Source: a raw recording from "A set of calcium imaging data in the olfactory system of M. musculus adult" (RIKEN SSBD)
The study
The authors use two-photon GCaMP imaging in living adult mice to record sensory neurons, their axon terminals in glomeruli, and mitral/tufted cells, comparing activity during nasal airflow and during odors at several dilutions.

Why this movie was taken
It is one trial of a concentration series with acetophenone, guaiacol and blanks; this one is acetophenone 1:300 (from the file label). The mouse is tracheotomized, with artificial sniffing, one cycle per 0.6 s (inferred). GCaMP3 (brighter when calcium rises) is in mitral/tufted cells, inferred to be dendrites in glomeruli. Both panels show the same 505 x 24 µm strip. Top: fluorescence, gray, lightly smoothed. Bottom: dF/F against the mean of 48-53 s, 4 µm blur: black no change, red +30%, yellow +80%, white +150% or more, blue -25%, cyan -50%. 198 frames, 0.111 s apart, each the mean of 3 scans, from 48.0 to 69.8 s of a 73 s recording. Stimulus times are not recorded; odor onset near 55 s is inferred from other trials in the series, and offset is unknown. No motion or bleaching correction; detector offset not subtracted.

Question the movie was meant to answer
Does fluorescence along the strip change during the odor trial, and if so where, when and in which direction?

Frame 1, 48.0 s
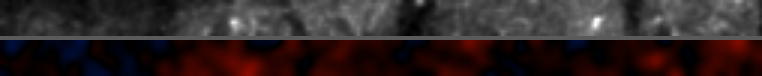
Mitral and tufted cells, the output neurons of the olfactory bulb, are resting here between odors while artificial sniffs probably still draw air through the nose. Each cell typically sends an apical dendrite into one glomerulus, where it branches into a tuft and receives glutamate from sensory axons that share a single odorant receptor. Local interneurons shape that drive, so an odor can excite some glomeruli and suppress others. Sensory neurons can also respond to airflow itself, which may give the tufts a sniff-locked rhythm before any odor arrives. Because the mouse breathes through its trachea, the experimenters control nasal flow separately from breathing, and can ask how acetophenone at 1:300 changes this ongoing activity.

GCaMP3 fills broad stretches of textured neuropil, probably several glomerular tufts, interrupted by dark gaps that may be blood vessels or glomerular borders. A few compact bright spots could be thick dendrites or small cell bodies. Calcium is near its baseline average: several patches sit modestly above it, up to roughly 10-15%, while the dim end of the strip shows faint dips. These could be spontaneous or sniff-driven calcium, or noise, which weighs most where fluorescence is low; one frame cannot separate them.

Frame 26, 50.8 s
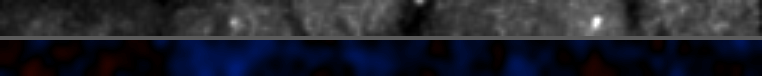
The mitral and tufted dendrites already carry a sniff rhythm, although no odor has arrived. Calcium in the two tufts between the dim end and the broad dark gap rises and falls by about 8% either side of baseline, with peaks near 48.6, 49.2, 49.8 and 50.4 s, one per 0.6 s sniff. The low values at 48.9 and 50.8 s are troughs of that rhythm.

The likeliest source is airflow: in other work sensory axons and bulb output cells lock to sniffs of odor-free air, partly because sensory neurons respond to mechanical pressure (PMC7378796). Each inhalation would then release a small glutamate volley into many glomeruli at once, and the two neighbouring tufts pulse almost together. Neuropil beyond the broad gap and past the last gap follows more weakly, at about 2-3%. The dim end pulses by about 4% on top of a slower drift, from about 8% below baseline at 48.9 s to 9% above at 50.4 s, which may be slow network activity or noise. Structures move sideways by far less than a micrometre, so lateral movement does not explain the pulses; depth movement could still add to them.

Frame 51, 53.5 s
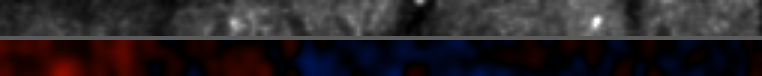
The tufts remain in their pre-odor state, each pulsing once per sniff. Calcium in the two neighbouring tufts peaks at about 51.0, 51.6, 52.2, 52.8 and 53.4 s, again by about 8% either way, so a moment-to-moment sign change mostly reflects which part of the 0.6 s cycle is caught rather than a change of state. The regularity suggests that every artificial sniff delivers a similar sensory volley.

The regions are not perfectly synchronous. The tuft beside the broad dark gap peaks about 0.05 s before its neighbour and about 0.1 s before the neuropil beyond the gap, as expected if separate glomeruli receive airflow drive with slightly different timing, which is known from other work. The shifts are small, so before odor the strip acts nearly as one population.

On top of the rhythm, the dim end and the neuropil past the last dark gap drift slowly within about 10% of baseline, and these drifts do not match each other. They could be spontaneous network activity or noise. No region has moved persistently away from baseline.

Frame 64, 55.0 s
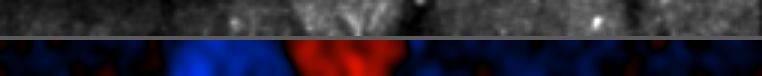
Two neighbouring glomerular tufts suddenly take opposite directions, probably as acetophenone reaches the nose. Until 54.8 s they pulse together with each sniff, within about 10% of baseline, and at 54.9 s both are in an ordinary trough. By 55.0 s GCaMP3 in the tuft beside the broad dark gap has jumped to about 18% above baseline, up to nearly 30% in its converging dendrites. In the adjoining neuropil around a compact bright spot it has gone on falling, to about 13% below on average and about 20% at its lowest. The rest stays near baseline.

Each domain is about 75-80 µm wide, glomerulus-sized, and the sign flips at a narrow dark border. That favours separate glomerular circuits over movement, since structures keep their places.

In the rising tuft, acetophenone-sensitive axons probably release glutamate, depolarizing dendrites and opening calcium channels. The falling tuft seems to miss its next airflow-driven upstroke, so its calcium may simply continue to clear. Inhibition by local interneurons could block that firing, or the odor may reduce its sensory input. This is a single moment, so persistence is the next test.

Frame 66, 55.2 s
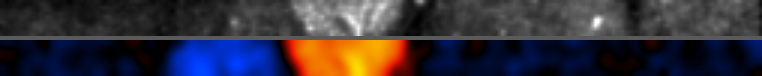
The excited tuft is now strongly driven, and its neighbour goes on sinking, so the opposite responses at 55.0 s were not a one-moment fluctuation. GCaMP3 in the rising tuft jumps from about 18% to 53% above baseline by 55.1 s, then nearly levels off at about 58%, reaching about 75% only where its dendrites converge. This fast-then-slow course would fit a volley of sensory input during one sniff, with calcium summing over a burst of spikes. The converging processes may lead because they are thick apical dendrites carrying back-propagating spikes, or because less unresponsive neuropil dilutes their signal.

The suppressed tuft slides from about 13% to 18% below baseline, with its lowest parts near 25%. At this point in the sniff cycle it should have been rising again, so the airflow-driven burst is missing and the remaining calcium is probably being cleared. Its slow descent beside an abrupt rise fits loss of drive, but does not tell whether inhibition or reduced sensory input removed it. Elsewhere calcium remains near or slightly below baseline, so the strong response stays confined to these two territories.

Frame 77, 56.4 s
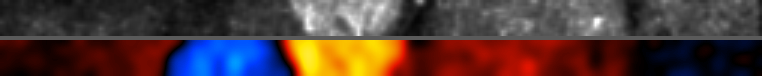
The excited tuft now pulses, probably with each sniff. GCaMP3 falls to about 31% above baseline at 55.4 s, climbs to about 73% by 55.8 s, dips to about 43% at 56.0 s and returns to about 74% by 56.3 s. Troughs about 0.6 s apart match the inferred sniff cycle, so each inhalation probably brings a fresh glutamate volley and calcium is partly cleared between bursts. The pulses are over twice as large as the airflow rhythm before odor. This supports the single-sniff reading of the first rise.

The suppressed tuft has lost its rhythm. It settles by about 55.6 s to roughly 24% below baseline on average, reaching about 35% at two spots, as expected if airflow-driven firing is held off throughout the cycle. Its descent follows a time constant of about 0.3 s, plausible for calcium and GCaMP3 decaying once firing stops.

Beyond the broad dark gap, neuropil joins in, to about 14% at 56.0 s and 16% and rising at 56.4 s, with a dip between. Before odor it never exceeded about 7%, so this is probably a weaker odor response beginning about one second later. The dim end's small rise at 56.4 s remains within its pre-odor range.

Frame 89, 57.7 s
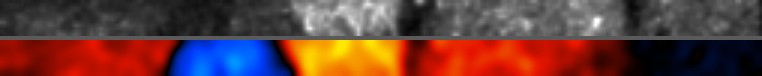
The excited tuft keeps receiving sniff-timed drive, while the neuropil beyond the broad dark gap joins in weakly and out of phase. GCaMP3 in the excited tuft dips to about 42% above baseline at 56.6 s, peaks near 82% at 57.0 s and 91% at 57.5 s, and falls to about 53% between them. The rising peaks suggest that drive is still building over successive sniffs.

The neuropil beyond the gap does the reverse: about 25-30% at 56.5, 57.1 and 57.75 s, but only 12-15% near the tuft's peaks. Before odor the two peaked within about 0.1 s of each other; now the neuropil follows by about 0.24 s, because the tuft peaks earlier in the sniff and the neuropil later. Strong odor input may make the tuft's axons fire sooner, while weaker drive or recruited inhibition delays the other. Lateral movement is too small to produce this.

The suppressed tuft holds near 24% below baseline without pulsing, so its silencing outlasts several sniffs. The dim end leaves its pre-odor range at 57.0 s and pulses to about 18% at 57.1 s and 24% at 57.6 s, so it too is probably being recruited.

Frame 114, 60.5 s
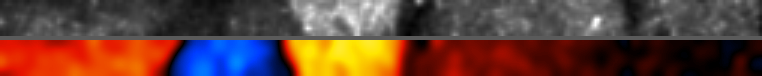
The dim-end neuropil is being recruited sniff by sniff. Its calcium pulses every 0.6 s, with peaks growing from about 32% above baseline at 58.3 s to 37%, 39% and 48% at 60.1 s, and troughs climbing from about 11% to 27%. Such growth could come from odor building up around its sensory axons or from facilitating glutamate release over repeated inhalations, which is known in other glomeruli (PMC8059884); gradual release from inhibition is another guess. Depth drift seems less likely, because the suppressed tuft between the two active regions holds steady near 23% below baseline.

The excited tuft peaks at about 90% near 58.1-58.7 s, then its peaks decline to about 83% at 59.3 s and 75% at 60.5 s, while its troughs fall from about 60% to 49%. Drive to this tuft is therefore weakening slightly, which could be sensory adaptation or more inhibition.

Neuropil beyond the gap still alternates with it, about 25-33% near the tuft's troughs and 12-18% near its peaks, again supporting offset sniff timing.

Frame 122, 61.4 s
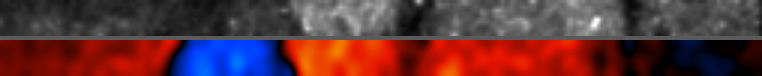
Both odor-excited territories are losing drive while still pulsing with each sniff. The dim end peaks near 45% above baseline at 60.6 s, but its next pulse at 61.2 s reaches only about 27%, and by 61.4 s calcium is down to about 17%, lingering most beside the suppressed tuft. The decline is therefore a weaker sniff response followed by calcium clearance, probably because less glutamate arrives or inhibition grows.

The excited tuft peaks at about 66% at 61.1 s, below its earlier pulses, with troughs near 48% at 60.8-60.9 s and 39% at 61.4 s. Sensory adaptation or falling odor in the nose could explain both declines. Beyond the gap, neuropil again rises as that tuft falls, but unequally: to about 19% at 60.7 s and 27% at 61.3 s. Its later-phase drive therefore probably varies from sniff to sniff. The suppressed tuft, still about 22% below baseline, ignores all these swings, which argues against whole-field movement.

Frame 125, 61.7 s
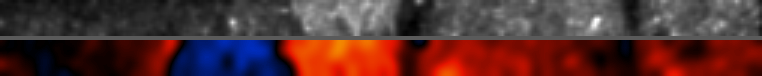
The suppressed tuft begins to escape its silencing, the first clear break in more than six seconds. Its calcium is still about 22% below baseline at 61.5 s, eases to about 17% below at 61.6 s and to only 10% below at 61.7 s, with the compact bright spot back near baseline. Rising GCaMP3 means fresh calcium entry, so firing has probably resumed as inhibition fades or airflow-driven input returns. The rise comes at the point in the sniff cycle where this tuft rose before the odor, so its airflow response may be returning unchanged. Odor leaving the nose could explain this; offset is not recorded, and one upstroke could still be a lone breakthrough.

The neuropil past the last dark gap, unresponsive until now, rises too, from about baseline to 15%, so the two may share airflow drive or release from inhibition. The excited tuft still pulses on schedule, to about 50% at 61.5-61.6 s, then falls to about 41%. Neuropil beyond the broad gap drops to about 15%, while the dim end nears baseline except beside the suppressed tuft. These mixed directions argue against a common movement.

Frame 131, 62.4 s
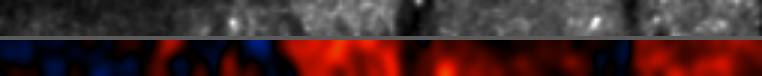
The suppressed tuft is regaining its sniff rhythm, so its rise at 61.7 s was not a single breakthrough. Its calcium peaks about 5% below baseline at 61.85 s, sinks to about 13% below by 62.1 s, then returns to baseline at 62.4 s, with the compact bright spot slightly above. The peaks are one sniff cycle apart and fall at the same point in the cycle as before the odor, with nearly the same size. Airflow-driven bursts are therefore probably resuming as inhibition loosens or sensory input recovers.

The excited tuft runs opposite, near 33% at 61.95 s, 46% at 62.2 s and 24% at 62.4 s. Before odor the two pulsed together, so it is this tuft that is now out of step, peaking about 0.24 s earlier in the cycle than it did at rest. Its peaks have halved from about 90%, suggesting waning odor drive, though sensory adaptation could do the same. Neuropil past the last dark gap pulses with the suppressed tuft, between about 8% and 17%, so both probably follow the ordinary airflow phase. The dim end slips slightly below baseline, ending its odor response.

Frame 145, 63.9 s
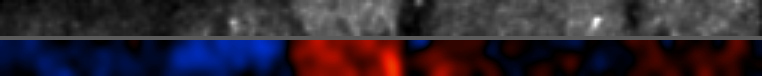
The excited tuft is losing its odor drive while still pulsing, as expected if acetophenone is leaving the nose. Its calcium peaks shrink from about 40% above baseline at 62.7 s to 30% at 63.3 s and 16% at 64.0 s. At 63.7 s it drops to about 5%, so little calcium now carries over between sniffs. Sensory adaptation could contribute. Only a thin process beside the broad dark gap keeps about 30% while the tuft around it falls. It may be a dendrite with more persistent activity: sideways drift here is under a micrometre, though a change in depth cannot be excluded.

The suppressed tuft alternates with it, at or slightly above baseline at 62.4, 63.1 and 63.6 s but about 11-12% below at 62.7, 63.4 and 64.0 s. Its airflow-timed bursts have therefore nearly recovered their pre-odor size. Neuropil beyond the broad gap rises with this tuft at 63.6-63.7 s, having rejoined its resting sniff phase.

Past the last gap, calcium also pulses with each sniff, to about 23% at 63.0 s and 17% at 63.6 s, with troughs of 5-10%, so its airflow response is now stronger than before the odor.

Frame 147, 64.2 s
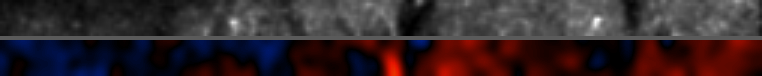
The tufts pass through half of a sniff-timed alternation, now with almost no odor-driven calcium left between pulses. The formerly excited tuft falls from about 16% above baseline to 9% at 64.1 s and nearly to baseline at 64.2 s, with one patch slightly below. The suppressed tuft climbs from about 12% below to around baseline, slightly above near the compact bright spot. Neuropil beyond the broad gap and past the last gap rises with it, to roughly 7-10%, so these regions probably share the airflow-driven phase they had at rest.

The excited tuft's fall is no faster than its ordinary fall within a sniff before odor, so calcium clearance between bursts is enough to explain it. Its baseline includes airflow-driven calcium, so clearance can carry it below that mean when a volley is weak.

The thin process beside the broad gap stays near 25-30% throughout, falling only slightly. It does not follow the tuft's mean, so it may be a dendrite whose calcium outlasts its neighbours', although a small change in focal depth remains possible.

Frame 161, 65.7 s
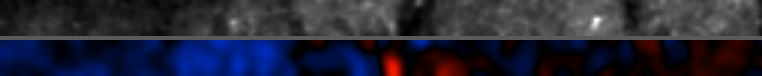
The former excited tuft has lost its odor response and now pulses weakly around and then below its resting level. Its calcium peaks at about 6% above baseline at 64.5 s, 2% at 65.2 s and 4% below at 65.7 s, with troughs of about 6% below at 64.9 s and 10% below at 65.5 s, deepest where its dendrites converge. The whole rhythm is drifting down, so lingering inhibition or weakened airflow input could explain this undershoot; bleaching is unlikely, because other regions keep their level. The suppressed tuft still alternates with it, near or slightly above baseline at 64.8 and 65.4 s but about 8-13% below at 64.5, 65.2 and 65.7 s. Its airflow-timed firing has therefore returned, while the odor-driven contrast between the two has gone.

Neuropil past the last gap bursts from about 5% at 64.5 s to 21% at 64.7 s, and pulses again to about 14% at 65.4 s before falling to 3% at 65.7 s. Both bursts come with the suppressed tuft's pulses, so this region probably answers each sniff with variable strength.

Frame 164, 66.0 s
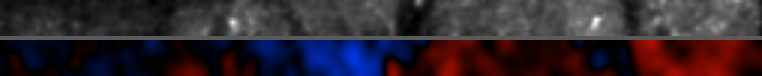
The bulb output dendrites go through another airflow-timed alternation, now without a clear odor response. The formerly suppressed tuft climbs from about 13% below baseline to baseline by 66.0 s, slightly above near its compact bright spot, so sensory volleys probably still make it fire on each sniff. The formerly excited tuft sinks from about 4% below to 13% below, and to nearly 20% where its dendrites converge. That deepens its 65.5 s trough about one sniff later, so the undershoot is recurring and growing; weaker airflow input or lingering inhibition could produce it.

Neuropil past the last gap rises from about 3% at 65.7 s to 13%, starting by 65.8 s, and neuropil beyond the broad gap follows to about 5%. The burst past the last gap therefore repeats on successive sniffs, with varying strength. The dim end also returns from about 7% below to near baseline, so the ordinary airflow phase is probably shared by all regions except the formerly excited tuft.

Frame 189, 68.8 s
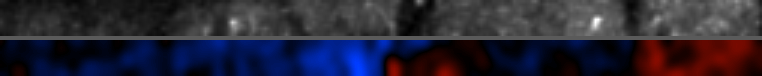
The formerly excited tuft now stays below its resting calcium, so its undershoot has become a sustained after-odor state with almost no sniff rhythm on top. GCaMP3 is about 6-7% below baseline near 66.3 s, then settles to about 13-17% below, swinging by only 1-2%. It is lowest, about 20-25% below, where the dendrites converge, which had also led the odor rise. Adapted sensory axons, lingering inhibition or an after-hyperpolarization could each cut its airflow-driven firing. Bleaching looks unlikely, because other regions reach or exceed baseline, and structures shift sideways by less than a micrometre. The thin process beside the broad gap also falls to about baseline by 66.6 s, so its persistent calcium has ended too.

The formerly suppressed tuft keeps pulsing once per 0.6 s sniff, up to about 1-4% above baseline and down to 9-11% below, nearly its pre-odor swing.

Neuropil past the last gap pulses with it, between about 4% and 17%, more strongly than before odor. Its raised activity therefore looks sustained, perhaps as a rebound after the odor or as spontaneous drift.

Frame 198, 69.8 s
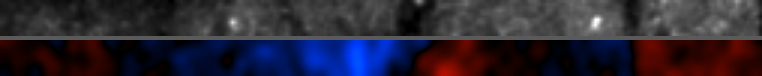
The airflow-timed rhythm outlasts the odor response, but the formerly excited tuft hardly takes part. The formerly suppressed tuft rises to about baseline at 69.05 s, falls to about 11% below at 69.4 s, returns to baseline at 69.6-69.7 s and drops again at 69.8 s, one pulse per 0.6 s sniff. Neuropil beyond the broad gap and past the last gap pulses with it, the latter between about 7% and 17% above baseline, so these regions probably share airflow-driven input.

The formerly excited tuft stays about 15-19% below baseline, and about 25% where its dendrites converge, with little visible alternation. Its airflow drive is probably still weakened by adapted axons or lingering inhibition. A blank trial of the same strip shows no such decline, which argues against bleaching.

Over the trial, then, probable acetophenone drive strongly excited one tuft and silenced its neighbour's airflow rhythm for more than six seconds; the first ends below baseline, the second back in rhythm. Neuropil beyond the broad gap and the dim end responded more weakly and later, and the rise past the last gap came only as suppression ended.

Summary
Mitral and tufted cells collect odor input through dendritic tufts in glomeruli, where sensory axons excite them and interneurons can inhibit them. Before 54.9 s, two neighbouring glomerulus-sized tufts pulsed almost together every 0.6 s by about 8% either way, probably driven by airflow at each sniff. At 55.0 s, probably as acetophenone arrived, they diverged. One rose to about 58% above baseline by 55.2 s, then pulsed with each sniff, its peaks reaching about 90%, as expected from repeated glutamate volleys. Its neighbour missed its next upstroke, sank within about a second to about 24% below baseline (35% at its lowest) and stayed there without pulsing until 61.5 s. Neuropil beyond the broad gap joined from about 56 s, up to about 30%, and the dim end from 57 s, with pulses growing to about 48% at 60.1 s and ending by 61.7 s. From 61.6 s the suppressed tuft regained its rhythm, while the excited tuft's peaks shrank and its response was gone by about 64.3 s. That tuft then sank to 15-19% below baseline and nearly stopped pulsing.

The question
Yes: GCaMP3 changes during the trial, and direction depends on the territory. The movie answers this clearly for two neighbouring tufts. One rises and the other falls at 55.0 s and both hold until about 61.5 s, far outside the 10% pre-odor range. The neuropil beyond the broad gap and the dim end also leave their pre-odor range, later and more weakly; neuropil past the last gap rises only after 61.6 s, by up to about 23%. Stimulus times are inferred, but other trials of the same strip support the attribution: a blank keeps the sniff rhythm with changes of only about 5%, and acetophenone 1:2700 repeats the opposite responses of the two tufts and the later undershoot, but barely moves the dim end. Lateral movement is under a micrometre, and the blank shows no matching bleaching; depth movement is not measured.

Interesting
1. Suppression removes the sniff rhythm, which returns at its old phase and nearly its old size as calcium recovers. Odor may therefore silence ongoing airflow-driven firing. I am confident of the sequence, less of the cause. Inhibition by interneurons is one explanation; in other work suppressive calcium responses in these cells nearly always came with reduced glutamate input (PMC8059884), so lost sensory drive is at least as likely. Imaging sensory axons and tufts together, with airflow stopped or GABA receptors blocked locally, would separate them.

2. Odor shifts sniff timing in opposite directions. Before odor the excited tuft led the neuropil beyond the broad gap by about 0.1 s; during odor it peaks about 0.08 s earlier in the cycle and the neuropil about 0.07 s later, so the two nearly alternate. The 1:2700 trial shows similar shifts. Strong input may advance firing, and weaker drive or inhibition delay it. Confidence is fairly high for the timing, low for the mechanism. Recorded sniff times and a changed sniff rate would test this.

3. The excited tuft ends below baseline, deepest where its dendrites converge, and with its airflow rhythm nearly lost. Adapted axons, lingering inhibition or after-hyperpolarization could explain it. Confidence in the undershoot is moderate to high, because it repeats at 1:2700 and is absent in the blank. Longer recordings and imaging of the sensory axons would show how it recovers and where it arises.

